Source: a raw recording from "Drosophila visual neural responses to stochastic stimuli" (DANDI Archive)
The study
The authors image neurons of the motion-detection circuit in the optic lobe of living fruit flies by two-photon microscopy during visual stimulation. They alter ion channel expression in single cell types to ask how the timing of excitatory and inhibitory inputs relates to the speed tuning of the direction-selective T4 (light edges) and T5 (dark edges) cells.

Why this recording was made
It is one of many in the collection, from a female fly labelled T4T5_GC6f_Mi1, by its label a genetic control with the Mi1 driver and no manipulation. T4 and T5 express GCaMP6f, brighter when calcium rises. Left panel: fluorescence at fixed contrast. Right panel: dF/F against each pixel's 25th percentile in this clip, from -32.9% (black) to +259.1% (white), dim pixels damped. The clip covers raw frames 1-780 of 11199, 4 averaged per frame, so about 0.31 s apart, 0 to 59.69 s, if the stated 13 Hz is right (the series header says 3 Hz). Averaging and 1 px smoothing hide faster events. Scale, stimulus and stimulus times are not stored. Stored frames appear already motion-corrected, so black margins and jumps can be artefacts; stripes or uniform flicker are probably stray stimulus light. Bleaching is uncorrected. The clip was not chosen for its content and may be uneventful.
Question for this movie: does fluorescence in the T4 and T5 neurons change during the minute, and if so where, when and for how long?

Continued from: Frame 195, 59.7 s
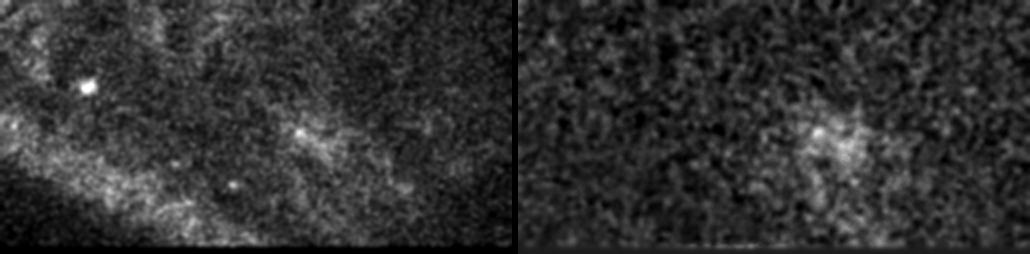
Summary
T4 and T5 neurons turn differently timed excitatory and inhibitory inputs from neighbouring points in space into direction-selective signals; GCaMP6f reports the calcium that follows. Here they were mostly at rest, interrupted by brief sweeps of calcium through neighbouring neurites. The first (11.1 to 13.2 s) ran from neuropil beyond the end of the dense band to the field edge opposite it, strongest at 12.3 to 12.6 s. The second (23.1 to 24.9 s) was weaker and ran the same general way. The third (33.5 to 35.4 s) was strong and ran inward from the field edge; the fourth (45.8 to about 47 s) followed its path weakly. A fifth began at about 59 s and repeated the first two strong steps of the first. Part of the dense band joined the first and third sweeps, by about 15%. A uniform background light, present even outside the tissue, rose around the first, third and fifth sweeps and fell during the second and fourth; it is probably stimulus light. Other control flies respond in the same windows. A recurring stimulus, probably bright and dark edges in turn, is therefore much more likely than spontaneous activity. All times assume 13 Hz.

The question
Yes. Fluorescence changes in small groups of neurites, mainly in neuropil away from the dense band and weakly in part of the band. Each of the four complete bouts lasted about 1.5 to 2 s, and single sites were strongly active for one or two 0.31 s steps, fading by about half per step, close to the indicator's own decay. Between bouts the terminals were quiet for roughly 8 to 11 s at this sampling, apart from one fibre that brightened modestly at 49.2 to 50.2 s. The 12.3 s frame shows a strong response and the 59.7 s frame a moderate one; the 28.3 and 42.8 s frames show rest. At 3 Hz, all durations would be about 4.3 times longer. The stimulus itself, T4 versus T5 identity and saturated peaks remain unknown.

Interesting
1. Activity ran toward the field edge in the first two bouts and inward in the next two, mostly through different neurites; the fifth repeated the first 48 s later. Different direction-tuned subtypes may have responded to motion in two directions. Confidence is high for the order in bouts one to three, moderate for the weak fourth, and moderate for this cause. Comparing later cycles of the full recording with the stimulus log would test it.

2. Bouts one, three and five came as background light rose, two and four as it fell. The first group may be T4 responses to bright edges and the second T5 responses to dark edges. Confidence is moderate: the light change is clear, but nothing labels the two cell types apart. Separate T4 and T5 drivers, with the frame rate settled, would test this.

3. Part of the dense band brightened near 12.6 to 12.9 s and 33.5 to 33.8 s, the rise shifting along it, but not in the second and fourth bouts. In another control fly a similar band responds strongly in the first and third bouts and not in the second. It may be the layer of T4 dendrites. Confidence is high that a local rise occurred, low to moderate on identity, since cell bodies or other fibres remain possible. Anatomical co-labelling would test this.

